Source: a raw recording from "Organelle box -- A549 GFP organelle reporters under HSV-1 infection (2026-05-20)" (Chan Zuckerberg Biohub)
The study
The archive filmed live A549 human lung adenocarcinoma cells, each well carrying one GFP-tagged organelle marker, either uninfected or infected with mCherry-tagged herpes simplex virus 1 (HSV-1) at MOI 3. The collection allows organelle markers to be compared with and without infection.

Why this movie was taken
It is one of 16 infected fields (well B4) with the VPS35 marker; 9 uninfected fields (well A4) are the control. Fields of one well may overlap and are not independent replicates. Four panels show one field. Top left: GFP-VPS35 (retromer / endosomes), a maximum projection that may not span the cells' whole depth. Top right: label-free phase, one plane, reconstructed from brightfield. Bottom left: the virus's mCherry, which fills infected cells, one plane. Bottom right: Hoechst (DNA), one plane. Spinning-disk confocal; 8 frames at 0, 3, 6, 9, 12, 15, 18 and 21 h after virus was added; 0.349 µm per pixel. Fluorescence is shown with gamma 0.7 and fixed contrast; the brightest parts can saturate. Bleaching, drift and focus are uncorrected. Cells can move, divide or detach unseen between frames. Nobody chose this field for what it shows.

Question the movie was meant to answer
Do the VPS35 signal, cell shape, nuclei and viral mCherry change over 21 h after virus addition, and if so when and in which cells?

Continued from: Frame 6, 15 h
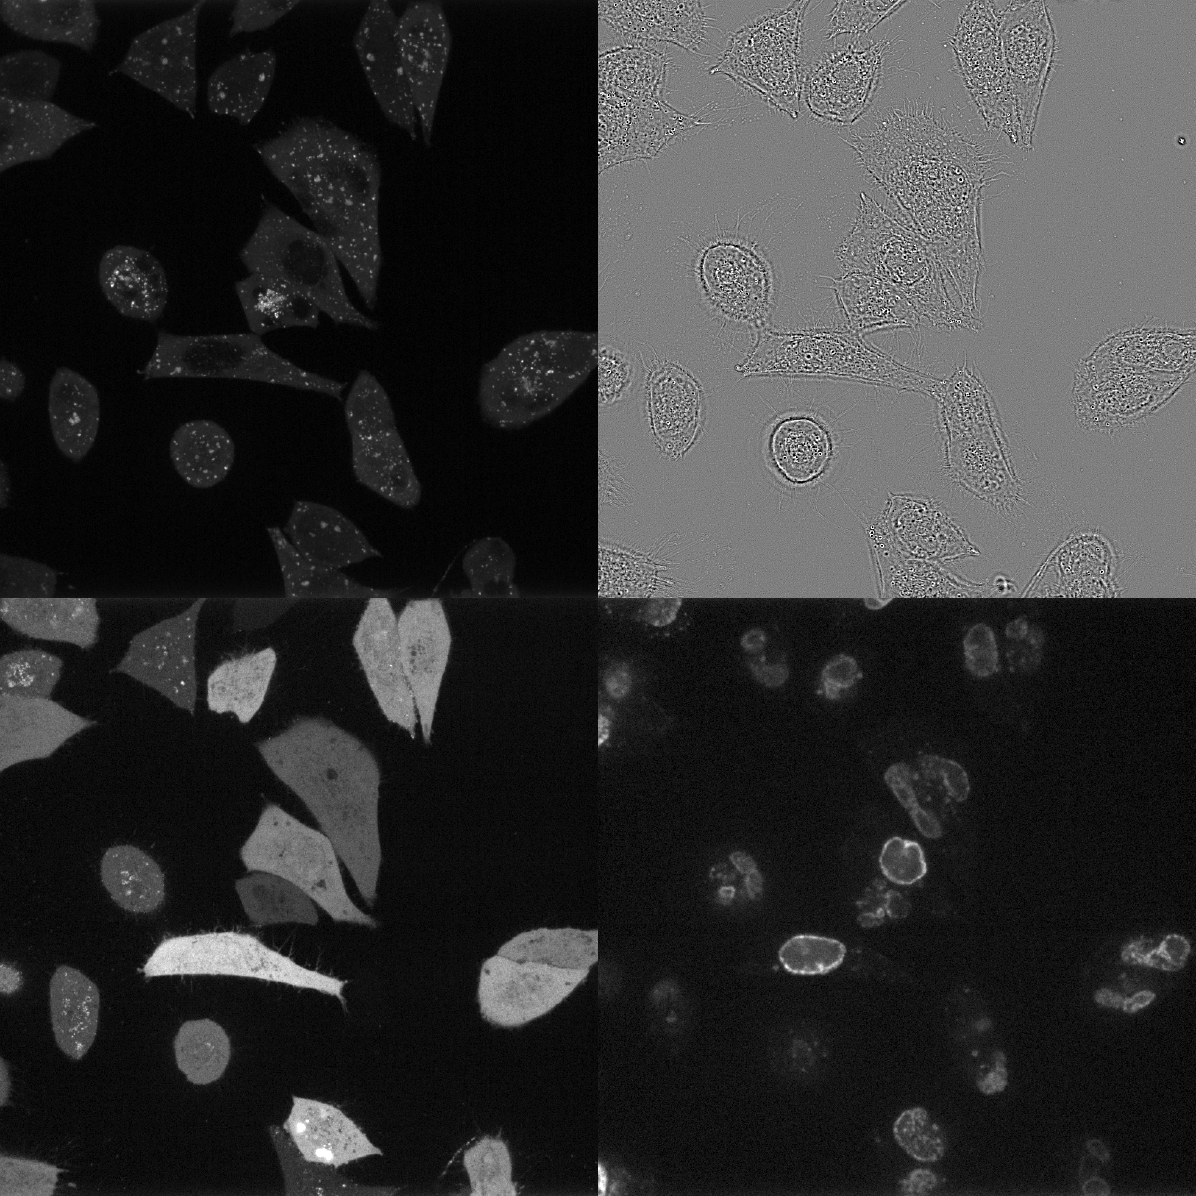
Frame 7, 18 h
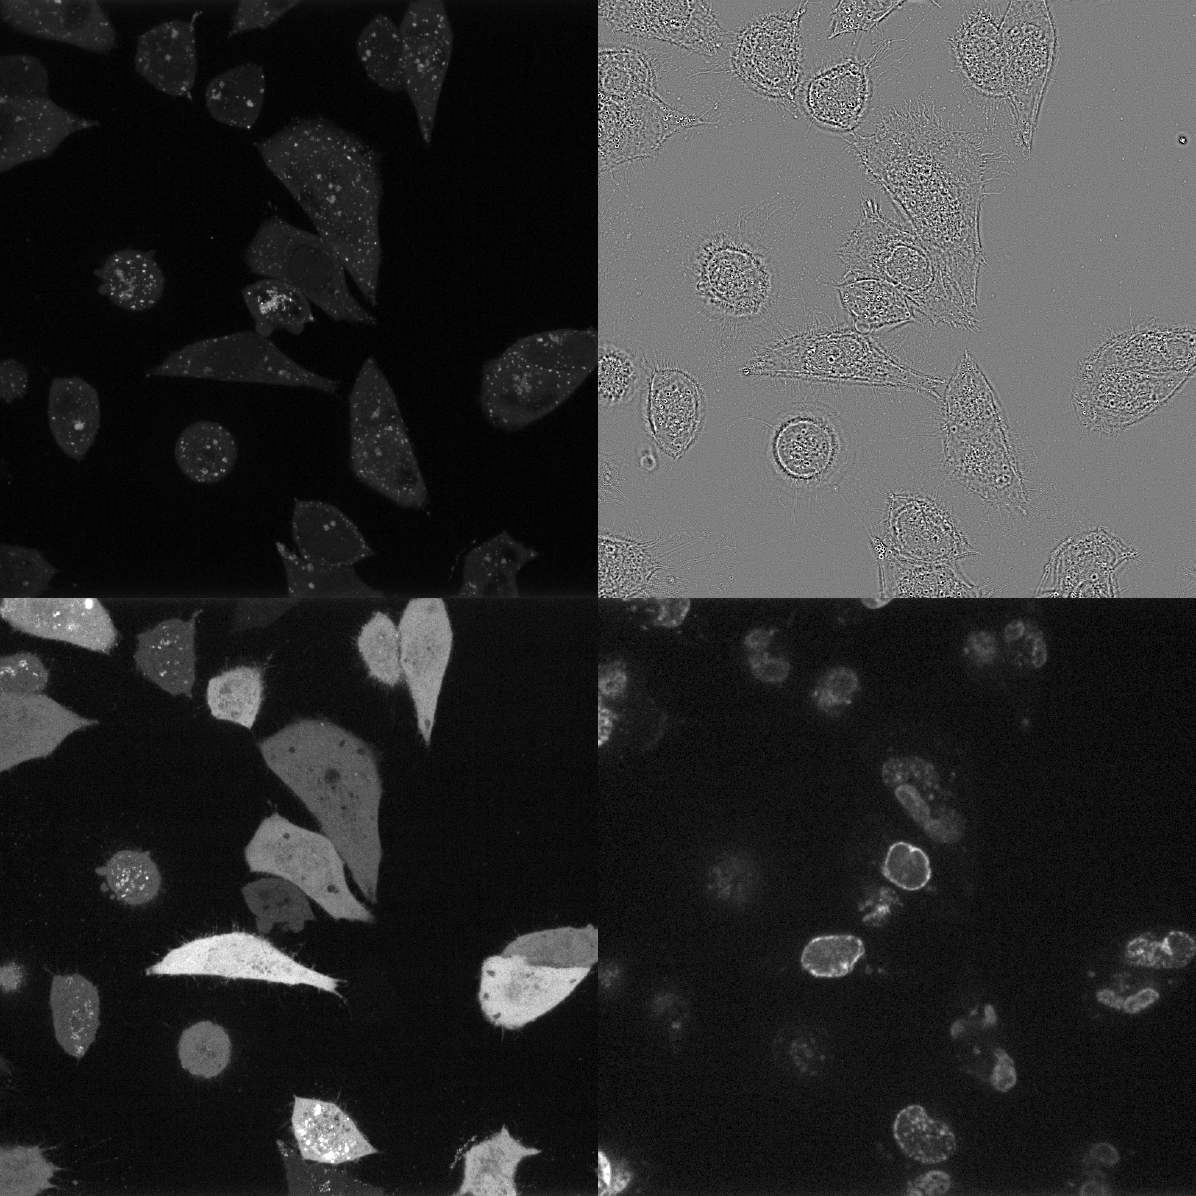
Two infected cells are now losing cortical control. The oval cell left of the centre, which made a transient bleb at 12 h, has drawn into a ball with several mCherry-filled blebs, and the compact neighbour of the angular cell has contracted again and bulges along its lower edge. Both are only modestly mCherry-positive, so this damage does not track reporter level. They retain mCherry, so their membranes have probably not ruptured; early apoptosis or contraction tearing the cortex from the membrane could explain the blebs. The oval cell's blurred Hoechst fits its nucleus lifting out of plane.

The reporter-negative cell with fragmented-looking nuclei has instead partly re-spread, keeping its VPS35 puncta. Its earlier contraction thus need not have required productive infection.

The still-spread tapered cell has now lost about half of its VPS35 puncta since 15 h, although its outline shrank much less, so retromer is probably leaving its endosomes. VPS35 puncta persist in both blebbing cells, so retromer release does not necessarily precede cortical damage.

In the island, the lower cell has brightened sharply while the cleft holds. Vacuole-like spots have multiplied in the probable syncytium, and the lower-edge cell's mCherry masses have given way to many smaller spots.

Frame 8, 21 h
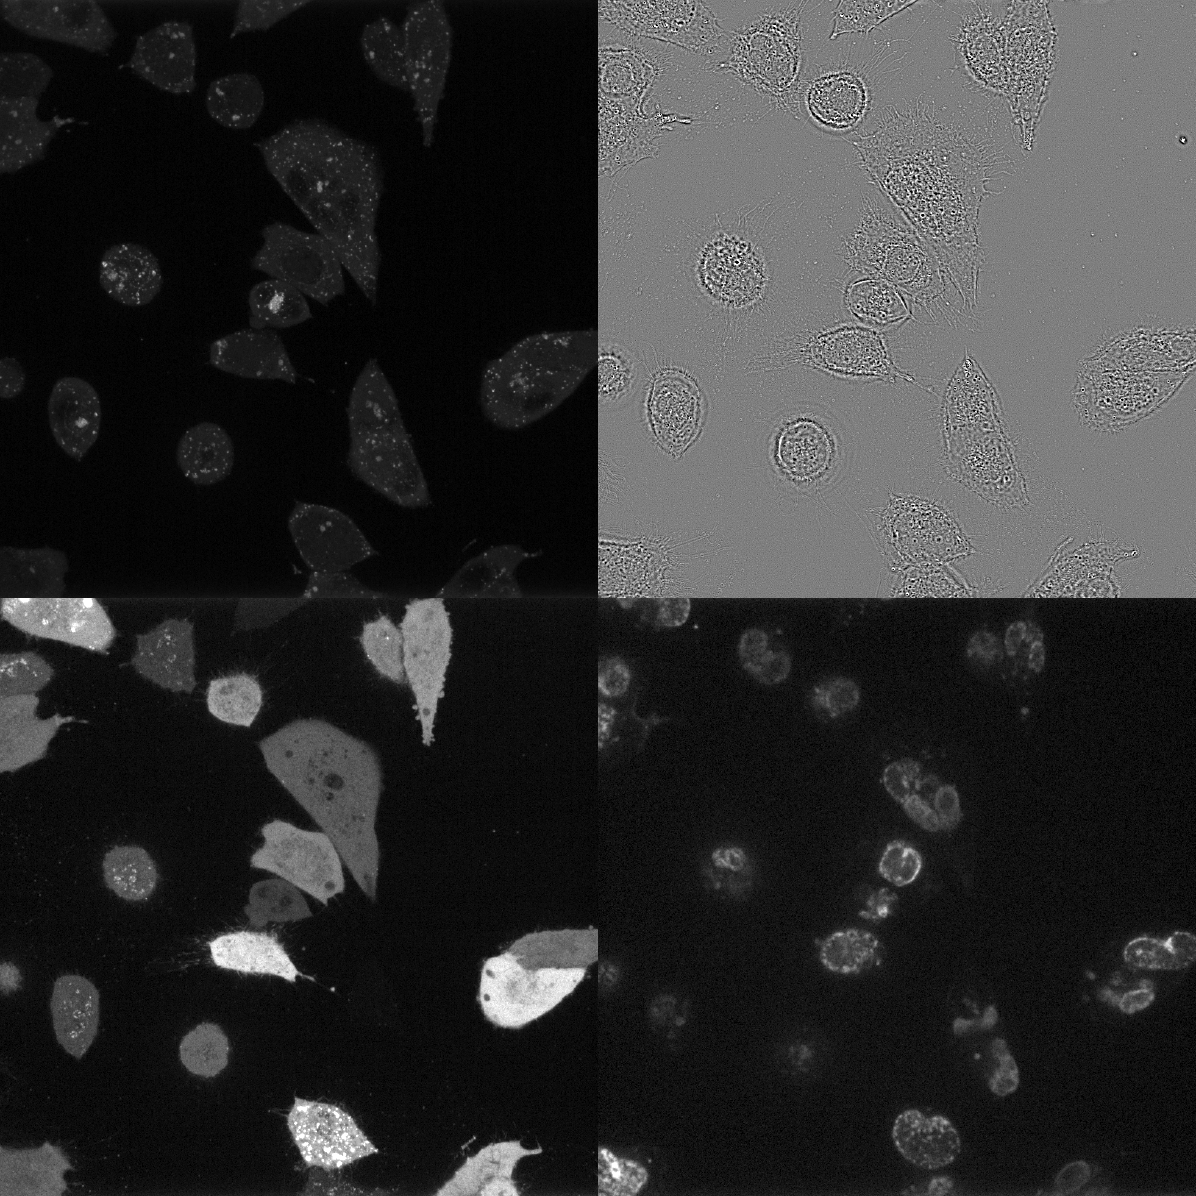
Two central infected cells are now giving up their hold on the substrate. The tapered cell, among the brightest for mCherry, has pulled in both tails, leaving reporter-filled retraction fibres, and the angular cell has withdrawn its trailing end. Both probably contracted as adhesions failed, but their retained mCherry argues against rupture. Reporter level does not set this: the angular cell is only moderately bright, whereas the island's lower cell, now about as bright as the tapered one, and the strongly positive lower-edge cell stay spread.

The tapered cell still has few VPS35 puncta although its contents are now crowded together, so flattening does not explain their loss. Since 9 h it has lost over half of its VPS35 signal, while the reporter-negative cell lost only about a sixth and kept its puncta, so bleaching alone cannot explain it either. The tapered cell's Hoechst rim has become patchier.

The oval cell has again reabsorbed its blebs and stayed round, so the early apoptosis suggested at 18 h now looks less likely than reversible cortical failure. Blebs now line the elongated cell of the top-edge pair, again with VPS35 puncta present.

The largest vacuole-like spot in the probable syncytium, about 6 µm across, has grown little since 18 h. The cell with fragmented-looking nuclei remains spread and mCherry-negative, so it either escaped infection or restricted viral expression.

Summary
Retromer assembles on endosomes from a cytosolic pool, so GFP-VPS35 marks endosomes in these A549 cells as puncta over a diffuse background. At 0 h the cells formed a flat, patchy sheet with smooth nuclei and no viral mCherry. By 3 h many had contracted, leaving retraction fibres, before any reporter appeared; cell cover fell from 62% to 30% of the field by 6 h, while uninfected fields kept spreading. Viral expression became detectable at 6 h, included most cells by 9 h, and then rose at very different rates, levelling off in some cells by 15 h. From 9 h, some positive central cells had round nuclei with Hoechst confined to a sharp rim, probably because viral replication compartments pushed chromatin outward; by 21 h the tapered cell's rim was patchy. Several cells re-spread between 9 and 15 h, two central cells very probably fused between 6 and 9 h, and vacuole-like spots grew from 12 h. One cell blebbed at 12 and 18 h and recovered each time. At 21 h the tapered and angular cells withdrew their tails, but other bright cells stayed spread. VPS35 signal and puncta declined in most infected cells, clustered in a few and were best kept in the reporter-negative cell.

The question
The movie and its controls answer it largely. Viral mCherry is clearest: absent at 0 and 3 h, faint at 6 h, widespread from 9 h, with one multinucleated-looking cell negative throughout. Shape changes by 3 h, before the reporter. Two other infected fields also lost cover by 3 h and three uninfected fields did not, so the loss goes with virus exposure, although one well of each kind cannot exclude a well effect. Nuclei pinch and crease at 3–6 h, then show marginal chromatin at 9–21 h in the angular and tapered cells; such hollow rims were not seen in two uninfected fields, and nuclei out of plane cannot be judged. VPS35 puncta per unit of cell area more than halved over 21 h in all three infected fields and fell by under a fifth in the three uninfected ones, so bleaching is not the main cause. From 9 to 21 h most tracked positive cells lost about 40–60% of their VPS35 signal and the negative cell about a sixth. Host shutoff, which HSV-1 imposes on cellular mRNA (PMC7925104), could contribute, as could rounding out of the projected depth. The tapered cell kept its puncta number until 15 h and about halved it by 18 h. Among positive cells, reporter level does not predict the loss.

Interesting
1. The reporter-negative cell contracted, partly re-spread by 18 h and kept VPS35 puncta and several nuclear pieces. It began with two oval nuclei that broke into pieces by 9 h, so it was not unaffected. It may have escaped infection or silenced the genome; abortively infected cells are known in HSV-1 cultures (PMC6570482). Its survival is clear, the cause unknown. Staining for ICP4 and viral-DNA FISH would tell these apart.

2. The compact neighbour gathered VPS35 into one juxtanuclear cluster, visible at 12 h and still present at 21 h, through spreading and contraction; a second small oval cell did the same by 15 h. Dynein-driven endosome collection near the centrosome is likely but untested. Pericentrin and EEA1 staining, nocodazole, and counts of such clusters in uninfected wells would test it.

3. The probable syncytium stayed only moderately mCherry-positive while its largest vacuole-like spot grew from about 3 µm at 12 h to 6 µm at 18 h, with bright VPS35 nearby. Disturbed endosomal membrane flow could swell endosomes. I am fairly sure of the vacuoles and of fusion, because mCherry confined to one cell at 6 h was even across both at 9 h, but less sure of the vacuoles' origin. Fluid-phase dextran, LAMP1 staining and a membrane dye would identify them, and a fusion-defective gB mutant would test fusion.

